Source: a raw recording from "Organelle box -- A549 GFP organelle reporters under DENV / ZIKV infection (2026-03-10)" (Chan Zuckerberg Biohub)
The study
Live A549 human lung adenocarcinoma cells, each well carrying one GFP-tagged organelle marker, were imaged every 6 h in two uninfected wells, one Dengue-virus well and one Zika-virus well. The collection allows organelle appearance to be compared across these conditions.

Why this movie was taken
It is one of 32 uninfected control fields with this marker, from well B1; nobody chose it for what it shows. Left panel: GFP-tagged NPM1, a nucleolus marker, as the archive's maximum projection, which may not span the cells' whole depth. Right panel: label-free phase of the same field, one plane, reconstructed from brightfield. 0.353 µm per pixel; spinning-disk confocal. There are only 4 frames, at 0, 6, 12 and 18 h after the first frame, so cells can move, divide or detach unseen between them. Filming began a few hours after virus was added to the infected wells; no virus dose is given. Fluorescence is reduced in size and shown at gamma 0.7 with fixed contrast; the brightest parts can saturate. No correction for bleaching, drift or focus was added. Fields of one well may overlap and are not independent replicates.

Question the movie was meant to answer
In uninfected cells, what do the NPM1 signal and the cells in phase look like over 18 h, and does anything change, as a baseline for the infected wells?

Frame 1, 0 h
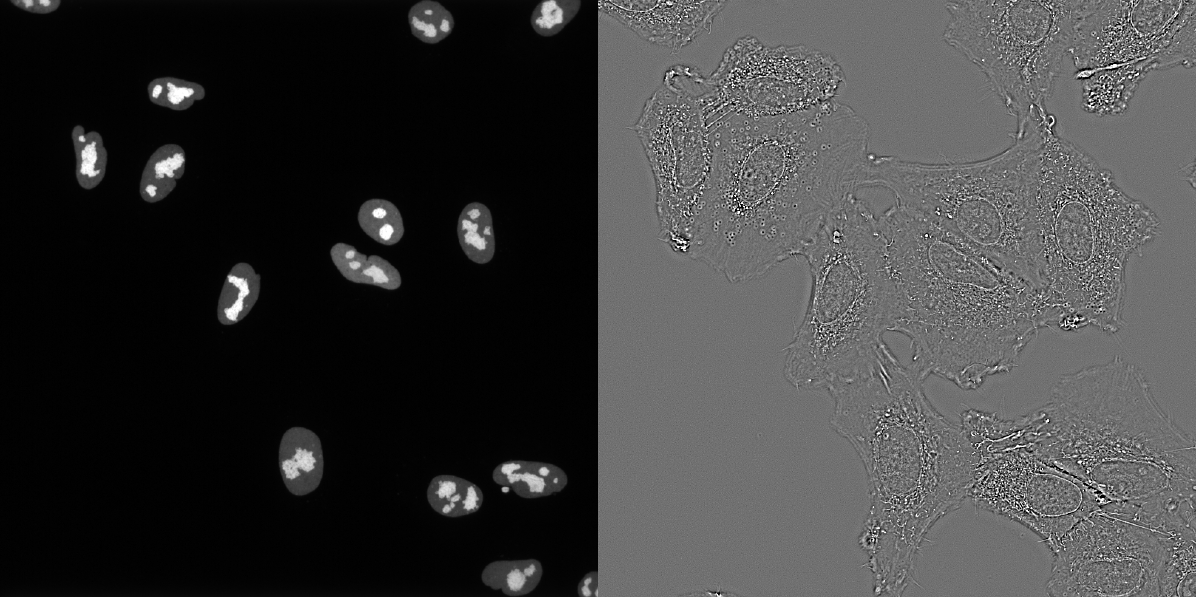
These A549 cells are all in interphase and hold most of their nuclear NPM1 signal in nucleoli, typically about 60% of it, the picture expected of cells steadily making ribosomes. NPM1 forms pentamers that condense with ribosomal RNA and proteins into the nucleolus's outer granular component, where ribosomal subunits mature; it also exchanges with a dilute nucleoplasmic pool. Both pools are visible here: one to several bright nucleoli per nucleus, a dimmer nucleoplasm, and almost no cytoplasmic signal.

Most nucleoli are lobed or elongated and probably fused from several bodies. In other work, blocking RNA polymerase I rounds nucleoli and can release NPM1, so these irregular outlines fit active rRNA synthesis without measuring it. Two neighbouring cells, one with just two compact nucleoli and one with a bilobed nucleus, have the brightest nucleoplasm in the field and keep under half their signal in nucleoli. They do not lack NPM1: it is shared differently between the two pools, perhaps reflecting cell-cycle stage or fewer binding sites in the nucleolus. Several nuclei are notched or lobed, and a small body as bright as nucleoli beside one elongated nucleus may be a micronucleus or bleb.

In phase, the cells are flat, well spread in loose islands with open space to move or divide into, and granular around the nucleus; none is rounded for mitosis. Flaviviruses replicate on ER membranes, but their capsid protein can enter nucleoli (shown for Zika virus, PMC5709411), so the infected wells ask whether NPM1 is disturbed. This field shows how much it varies without virus.

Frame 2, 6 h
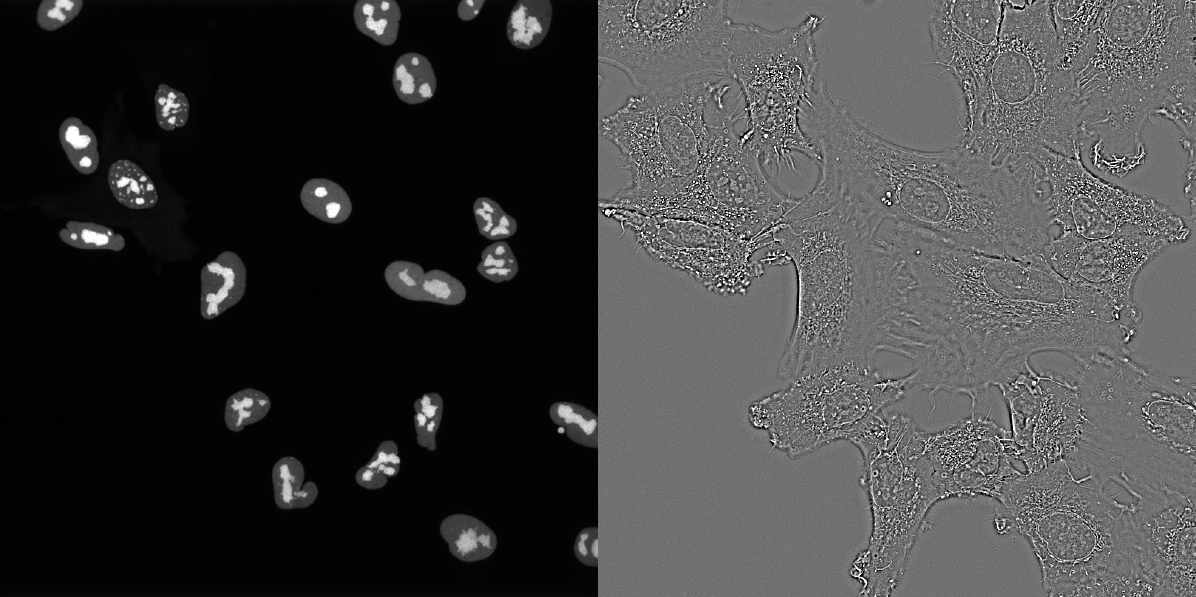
Over this interval some of these uninfected cells have probably divided, with mitosis itself falling between frames: about 15 nuclei in view have become about 21, though migration across the edge adds some.

The clearest case is at upper left, where three nuclei have become four. Two now hold many small NPM1 foci among irregular nucleoli, with faint NPM1 signal in the surrounding cytoplasm. In other work, mitosis disperses NPM1, which then returns to the nucleus and passes through prenucleolar bodies that feed the new nucleoli. These are therefore probably sister cells in early G1, although stress could also scatter NPM1. Two small adjacent nuclei at right probably replace one larger nucleus, and four smaller nuclei at lower centre may come from two parents.

Where cells appear not to have divided, nucleoli keep their character: one nucleus still has two compact bodies. A small NPM1-positive body still sits beside a likely match for the earlier elongated nucleus, favouring a micronucleus over a passing bleb.

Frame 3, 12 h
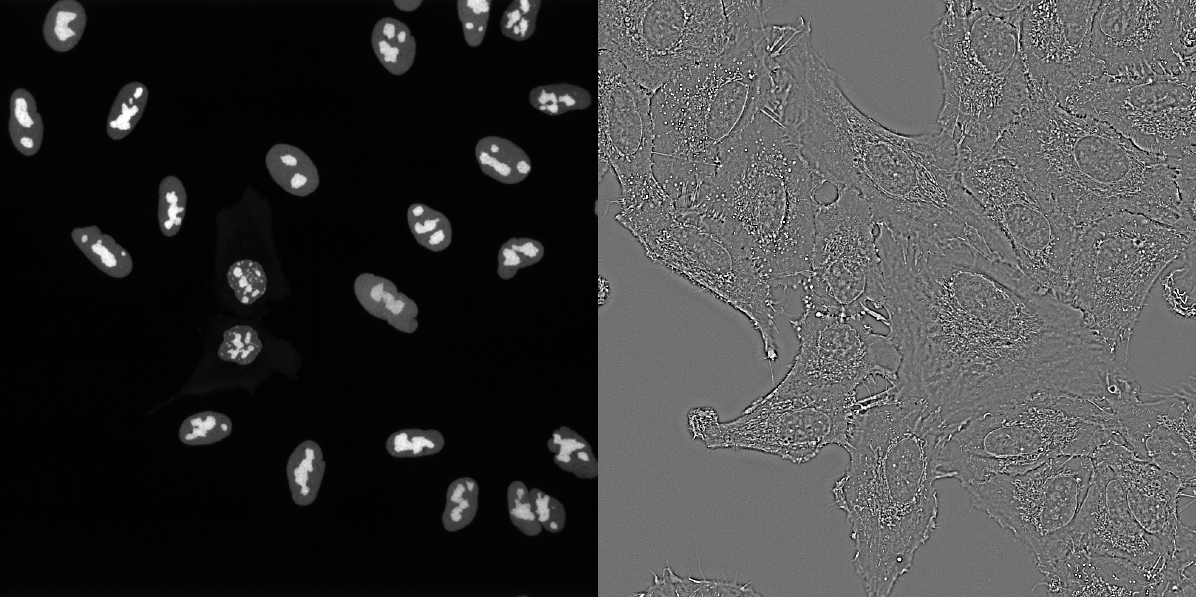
Two more cells have probably divided, and the earlier likely daughters have rebuilt their nucleoli. A large nucleus with one curved nucleolus at centre-left is gone; near its place lie two nuclei a little over half its area, with scattered NPM1 foci, irregular nucleoli and faint cytoplasmic signal. Phase shows both cells already flat and spread, so these are probably sisters in early G1, still importing NPM1 and gathering it from prenucleolar bodies. At lower right, another large nucleus is gone and a closely apposed pair of smaller nuclei lies nearby, with mature nucleoli and no foci, so that division probably came earlier in the interval. Phase resolves no border between the two, so one binucleate cell is also possible, and the pairing is less certain than the first.

The upper-left group still has four nuclei, but none retains the numerous foci or visible cytoplasmic NPM1 seen at 6 h. Their NPM1 is now in a few larger nucleoli. That recovery favours early G1 over persistent stress, though individual matches are uncertain. The paired nuclei at right have probably moved apart and enlarged.

In the bilobed nucleus, two separate nucleoli now appear joined, perhaps by fusion, although projection could overlap them. It and the nucleus with two compact nucleoli still hold only about 40% of their NPM1 signal in nucleoli, against about 60% typically, so this unusual partitioning is stable for 12 h.

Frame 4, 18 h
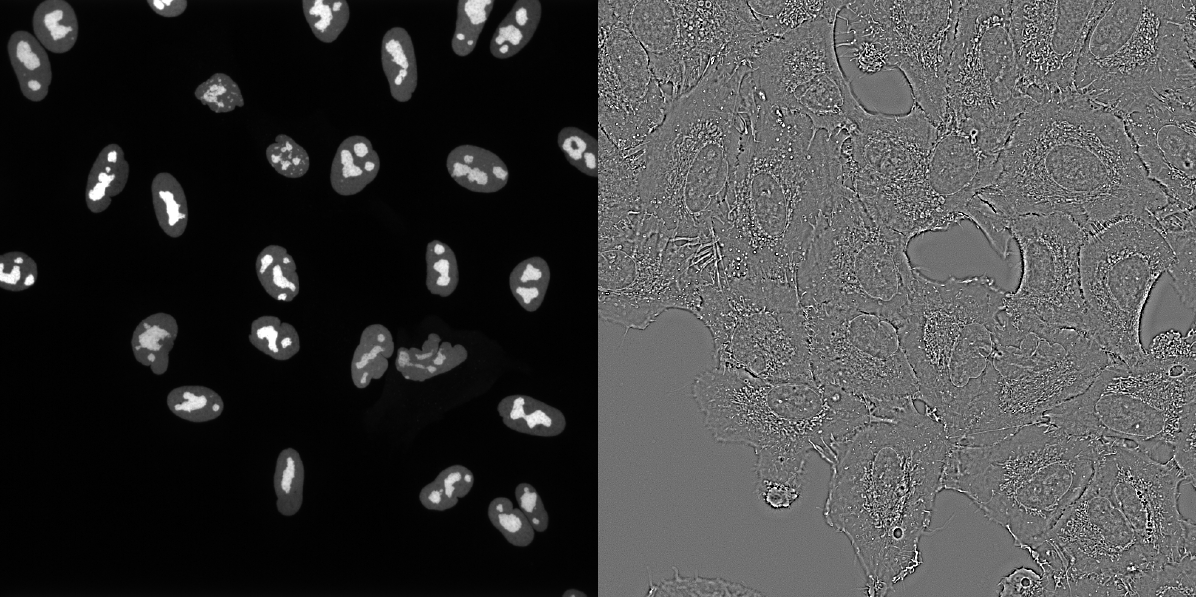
These uninfected cells keep cycling, and the likely daughters seen at 12 h have now rebuilt their nucleoli. That pair, slightly displaced, has lost its small foci and visible cytoplasmic NPM1; each nucleus has grown by a quarter to a third and holds a few large bodies, supporting early G1 over lasting stress.

The bilobed nucleus has probably divided: two lobed nuclei lie nearby, and both share its low nucleolar fraction, about 35–40% of nuclear NPM1 signal against about 60% typically, as expected if sisters inherit the same state. At about 240 and 260 µm² they are far larger than other recent daughters (about 150–210 µm²), so the parent may have been polyploid. One is deeply lobed, with thin, irregular nucleoli, and faint cytoplasmic NPM1 extends around it but is much weaker around its partner. Uneven nuclear reassembly, a leaky envelope or chromosome missegregation could explain that difference, and incomplete cytokinesis cannot be excluded.

At upper centre-left, two separated nuclei of equal size with scattered foci are probably another early-G1 pair. The nucleus with two compact nucleoli is no longer identifiable and may be their parent.

Nuclei in view, counting those cut by the edge, rise only from about 26 to 29, partly perhaps by migration, and cells fill gaps. NPM1 otherwise stays nucleolar, so scattered foci or faint cytoplasmic signal alone would not indicate infection.

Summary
NPM1 concentrates in the granular outer part of the nucleolus, where ribosomal subunits mature, and exchanges with a dilute nucleoplasmic pool. In other work, mitosis disperses nucleolar components, and NPM1 then returns to the daughter nuclei through small prenucleolar bodies.

At 0 h all these A549 cells are in interphase, with bright, mostly lobed nucleoli and open space around them. At 6 h two nuclei at upper left hold many NPM1 foci with faint cytoplasmic signal, probably sisters in early G1, and other nuclei have been replaced by smaller pairs. By 12 h the upper-left group has rebuilt larger nucleoli, a second early-G1 pair has replaced a large nucleus at centre-left, and an apposed pair at lower right probably marks another division. By 18 h the centre-left pair too has recovered, another likely early-G1 pair has appeared, and a bilobed nucleus has probably divided.

Nuclei in view, including those cut by the edge, rise from about 15 to 21, 26 and 29, through probable division plus some migration, and cells fill much of the space. No mitosis was caught, and lineages are inferred from position, size and appearance.

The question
The movie answers it partly. NPM1 in uninfected cells stays mainly nucleolar in all four frames, typically about 60% of the nuclear signal, with stable differences between cells in nucleolar shape and in how NPM1 is split between nucleolus and nucleoplasm. What changes is cell density and, in a few cells per frame, NPM1 distribution: scattered foci at 6, 12 and 18 h, sometimes with faint cytoplasmic signal, gone from the earlier pairs by the next frame. Phase shows flat, spread cells, growing more crowded, without widespread rounding or detachment. Three other uninfected fields, from both control wells, show the same typical nucleolar share and also contain cells with dispersed NPM1 or paired daughters, so neither is peculiar to this field. Infected wells should therefore be compared by the fraction of cells affected and its persistence. A few fields cannot set the normal range, and six-hour gaps, saturation and projection hide rapid or subtle changes.

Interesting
1. Nuclei with scattered foci or cytoplasmic NPM1 make up about 10% of nuclei at 6, 12 and 18 h, and recover within 6 h where followed. They may mark early G1, and their frequency could report division rate. Other uninfected fields show what look like earlier stages: paired cells with brighter cytoplasm and finer foci. Fairly confident; test with 5–10 min imaging and a histone or FUCCI reporter.

2. The bilobed nucleus sits in a very large, spread cell at 12 h; its likely daughters at 18 h are unusually large, and one is deeply lobed with cytoplasmic NPM1. The parent may have been polyploid, or division may have missegregated chromosomes. The small body seen elsewhere at 0 and 6 h, as bright as nucleoli, could be a micronucleus, also suggesting instability. Low to moderate confidence; test with DNA content, lamin staining and live chromosome imaging.

3. The bilobed nucleus and the one with two compact nucleoli keep under half their NPM1 signal in nucleoli from 0 to 12 h, with a brighter nucleoplasm than their neighbours. They may transcribe less rRNA, or have fewer active rDNA clusters. Stress can also move NPM1 into the nucleoplasm (PMC6551681), but such nuclei occur in other uninfected fields too, so a bright nucleoplasm alone would not show infection. Low confidence on cause; test with EU labelling, UBF staining and tracking.

